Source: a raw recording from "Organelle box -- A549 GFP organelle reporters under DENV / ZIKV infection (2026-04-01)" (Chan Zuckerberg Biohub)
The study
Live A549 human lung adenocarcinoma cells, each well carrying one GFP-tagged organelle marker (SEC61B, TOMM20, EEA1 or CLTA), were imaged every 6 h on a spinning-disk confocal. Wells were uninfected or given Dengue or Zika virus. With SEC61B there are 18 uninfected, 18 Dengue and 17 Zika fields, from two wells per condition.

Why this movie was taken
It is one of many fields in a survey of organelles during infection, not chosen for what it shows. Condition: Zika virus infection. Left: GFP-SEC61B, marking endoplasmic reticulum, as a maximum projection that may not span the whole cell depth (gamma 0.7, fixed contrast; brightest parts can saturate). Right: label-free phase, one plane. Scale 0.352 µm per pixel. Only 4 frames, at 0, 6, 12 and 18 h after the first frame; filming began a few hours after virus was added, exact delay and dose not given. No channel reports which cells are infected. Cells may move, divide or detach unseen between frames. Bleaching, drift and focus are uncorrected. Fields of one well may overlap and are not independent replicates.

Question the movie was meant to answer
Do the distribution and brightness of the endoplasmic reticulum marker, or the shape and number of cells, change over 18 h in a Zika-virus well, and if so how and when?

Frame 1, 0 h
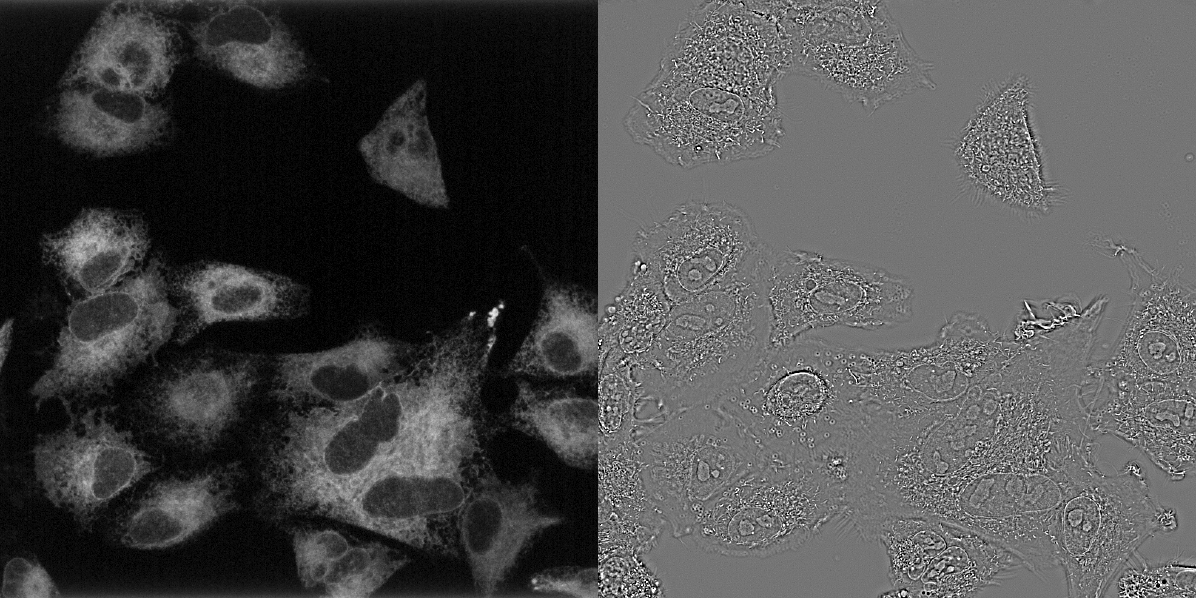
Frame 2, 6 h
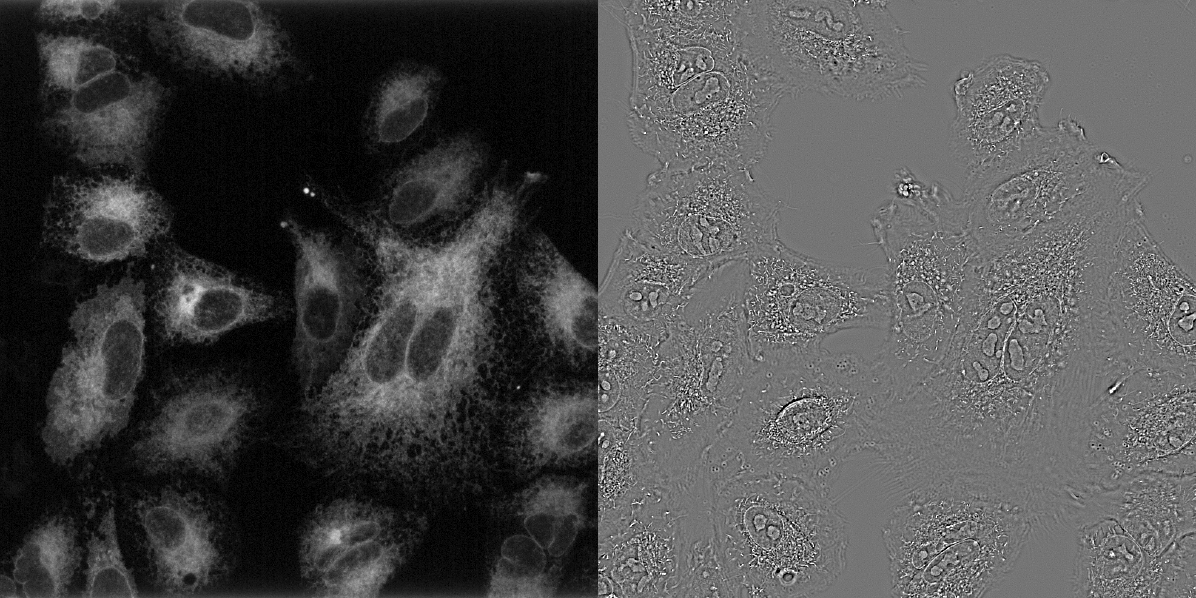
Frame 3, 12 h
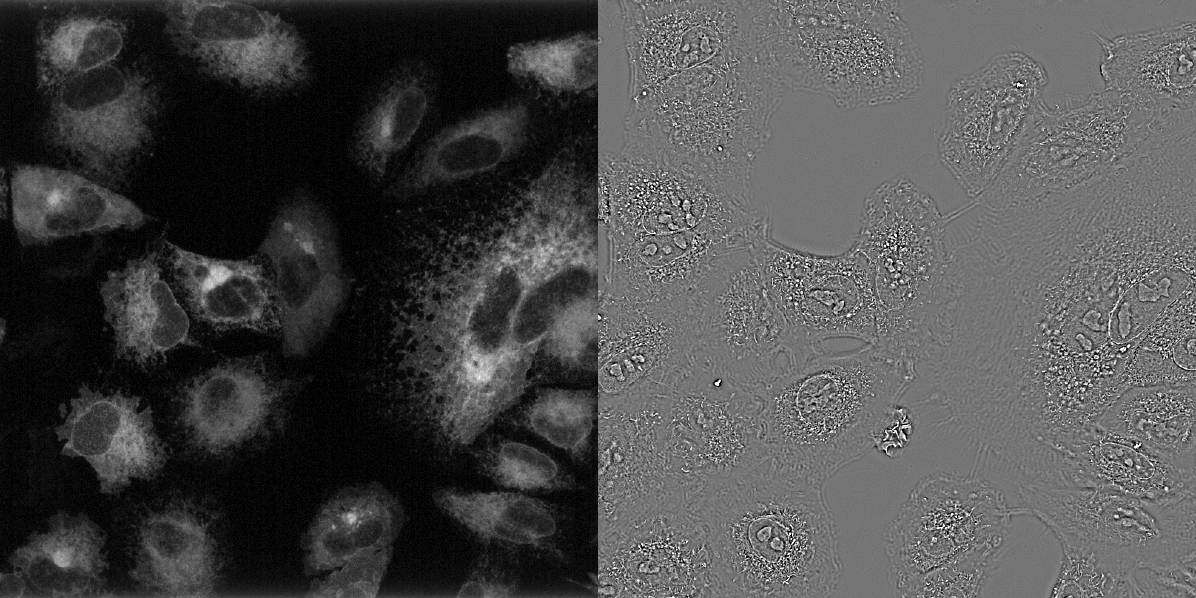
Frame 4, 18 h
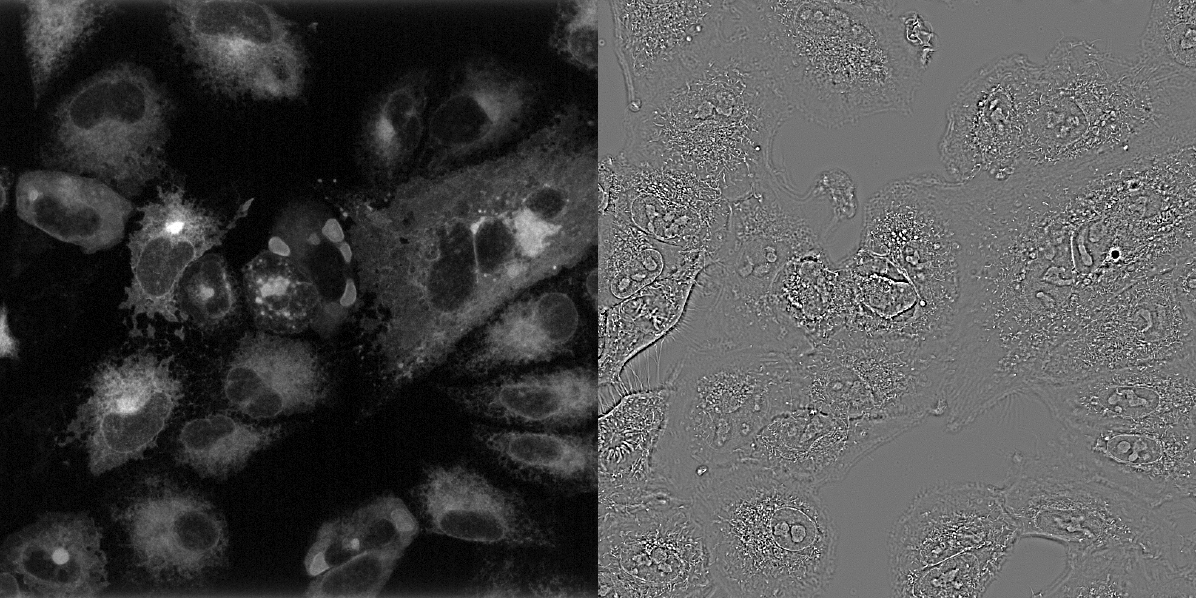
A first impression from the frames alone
Lace-to-smooth conversion of the giant cell's ER may start on the side of the focus. Seen: at 6 h this cell has lace all around. At 12 h the cytoplasm just beyond the new focus is already more continuous, with discrete dark holes at its edge, while the other side is still sparse lace with broken spots. At 18 h the smooth signal reaches the margin and only a few sharp holes remain. The nuclei stay dark, so released GFP filling the cell is unlikely. Inference: tubules may be merging into fenestrated sheets, or the ER may be packing below resolution, in a regional order rather than everywhere at once. The notes report loss of lace but not this half-converted state. In other work, the flavivirus protease cleaves the ER-phagy receptor FAM134B, one possible route to ER expansion. The movie cannot test this.

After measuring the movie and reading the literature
Giant cell's lacy ER smooths, not focus-first
In a Zika-virus well one giant cell lost its lacy endoplasmic reticulum between 12 and 18 hours, but measurements in that cell do not show that the smoothing began beside its bright spot, and two large uninfected cells also lost some texture.

Said first: the test the claim needs, smoother ER nearer the focus at 12 h in this cell once brightness is allowed for, came out against it. The tests that could settle the biology (z-stacks, minute-scale imaging, an infection marker, sheet and tubule markers) cannot be run on this movie.

ER in a flat cell is lace at the thin edge and haze near the nucleus, where it is deeper. A sector of smooth ER may be only a thicker sector. In the named cell, lace contrast at matched brightness has no relation to distance from the focus (rho 0.02; -0.04 to 0.05). The focus side is about 7% smoother than the upper right and the upper-left rim is 18-31% rougher, so an asymmetry exists, but it singles out the thinnest edge. Connected mesh with holes is present at 6 h, before the focus, and far from it at 12 h. A 6 h point with no focus gave a larger rho, 0.18.

The loss of lace by 18 h is plain in this one cell: CV 0.297 to 0.137 in a careful outline, 0.244 to 0.167 in a cruder circle. Sharp septum, similar noise and darker nuclei argue against defocus and freely diffusing GFP. The maximum projection may still miss part of the depth and merges layers, so packing, thickness and sheets cannot be told apart; four frames also hide the transition.

Controls weaken any Zika-specific reading. Two of two uninfected large cells followed to 18 h also lost contrast from 12 to 18 h (0.201 to 0.179; 0.204 to 0.154), though they keep a lacy rim by eye, and whole Zika fields do not smooth consistently. Focus-bearing cells were seen in both other Zika movies and in the Dengue movie, not clearly in two uninfected ones.

One result favours the reader. A large Dengue cell, lacy with a focus at 6 h, is smoother near its focus at 12 h (residual rho 0.24-0.29) and smooth to its margin at 18 h. Its focus is central, so distance from the margin is confounded. Four other focus-bearing tests gave 0.03, -0.22, 0.06 and -0.50.

The nearest opened paper, PMC10754076, already describes live gathering of ER into moving perinuclear compartments; PMC9640912 describes rising perinuclear ER signal in Dengue. What is left is a description of lace loss in a few large cells. Cause, mechanism and infection of these cells are untested. Focus-first order: not supported in this cell.

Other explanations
1. Smoothing spreads from the focus. For: eye impression, 5-7% lower residual CV beside the focus, and the Dengue giant (raw rho 0.71-0.75, residual 0.24-0.29), whose focus is central, so distance from focus is confounded with depth from the margin, and blocks overlap. Against: the named cell; fenestrated ZIKV2_6 cell 0.03, round ZIKV2_6 cell -0.22, small main-movie cell 0.06, ZIKV2_3 smooth cell -0.50 at 12 h; the ZIKV2_3 cell was smooth at 0 h (CV 0.073) before its focus was bright; a small cell keeps lace beside a bright focus at 18 h. About 15%.
2. Focus-independent regional order, upper-left last. For: residual 1.18-1.31; a scan of reference points gives its strongest value, rho -0.41, toward 120-150 degrees. Against: this is the thinnest edge, with almost no ER in the lamella beyond, and noise inflates CV in dim blocks. About 15%.
3. Defocus, or a projection that misses part of the cell. Against: sharp septum, puncta and similar noise. About 15%, since uninfected cells also lose contrast at 18 h and the raw stack is not available.
4. Freed GFP filling the cell: nuclei darken, about 5%; large fragments or mislocalised marker not excluded.
5. Ordinary behaviour of large flat cells as the field crowds. For: the two uninfected cells, interior CV 0.11-0.14. Against: no uninfected cell seen goes smooth to a sharp edge with a focus. About 20% as the main cause.
6. Tubules merging into fenestrated sheets: cannot be tested here.

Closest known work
Nearest: PMC10754076 (opened, passages). Live SIM of Zika-infected cells: ER clusters start at perinuclear and peripheral sites, grow, merge, move and converge near the nucleus, taking about 50% of intracellular ER. Same: live perinuclear ER focus, which may move. Different: other reporter; no smoothing of the remaining ER spreading from a focus in the passages read.
PMC9640912 (opened, passages): live Dengue reporter; perinuclear ER signal rises over 20 h in infected and not in uninfected U2OS cells. Its reference list names Lennemann and Coyne 2017 on NS2B3 cleavage of FAM134B, so that paper's title is confirmed but it was not opened (27 did not return it). Different: intensity, not lace texture, in passages read.
PMC7708840 (opened, passages): STED, ERmoxGFP and Sec61beta-GFP in U87 cells; Zika induces dense central tubular matrix with few small sheet-like structures; peripheral 'sheets' can be dense tubular matrices. Different: central ER, no regional order in time.
PMC7381349 (opened, passages): cites ER rearrangement in Zika infection; no such sequence in passages read.
PMC13517270, PMC8472773, PMC6971992, PMC11721386 not opened.
Left as new: only a description of whole-cell loss of lace in a few large cells, without a tested cause.

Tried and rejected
Depth-and-angle sectors could not be compared because CV follows brightness. Patch topology did not mark conversion: it is high at 6 h and far from the focus. Raw CV rising with distance vanished after brightness control in the fenestrated ZIKV2_6 cell (0.65 to 0.03) and the small main-movie cell (0.68 to 0.06), but not in the Dengue giant (0.71-0.75 to 0.24-0.29). The ZIKV2_3 cell at 0 h gave 0.50 before its focus was bright, and -0.25 at 6 h. Whole-field CV at mean 20-35 does not fall in either ZIKV2 movie from 12 to 18 h (0.218 to 0.231; 0.248 to 0.244), falls slightly in main (0.203 to 0.182) and Dengue (0.219 to 0.206), and also in uninfected (0.222 to 0.217; 0.212 to 0.204): no field-wide smoothing in Zika. The Dengue giant at mean 20-35 went 0.222, 0.276, 0.195, 0.180, a 12-18 h fall no larger than uninfected. Blob counts rose in one uninfected movie too (5 to 14) and were rejected as not focus-specific. Block p-values ignore spatial correlation. Outlines are by hand; the cell is cut by the edge and overlapped at 12 h. Tests not possible: z-stack thickness, finer time steps, infection marker, tubule and sheet markers, FRAP, electron microscopy.

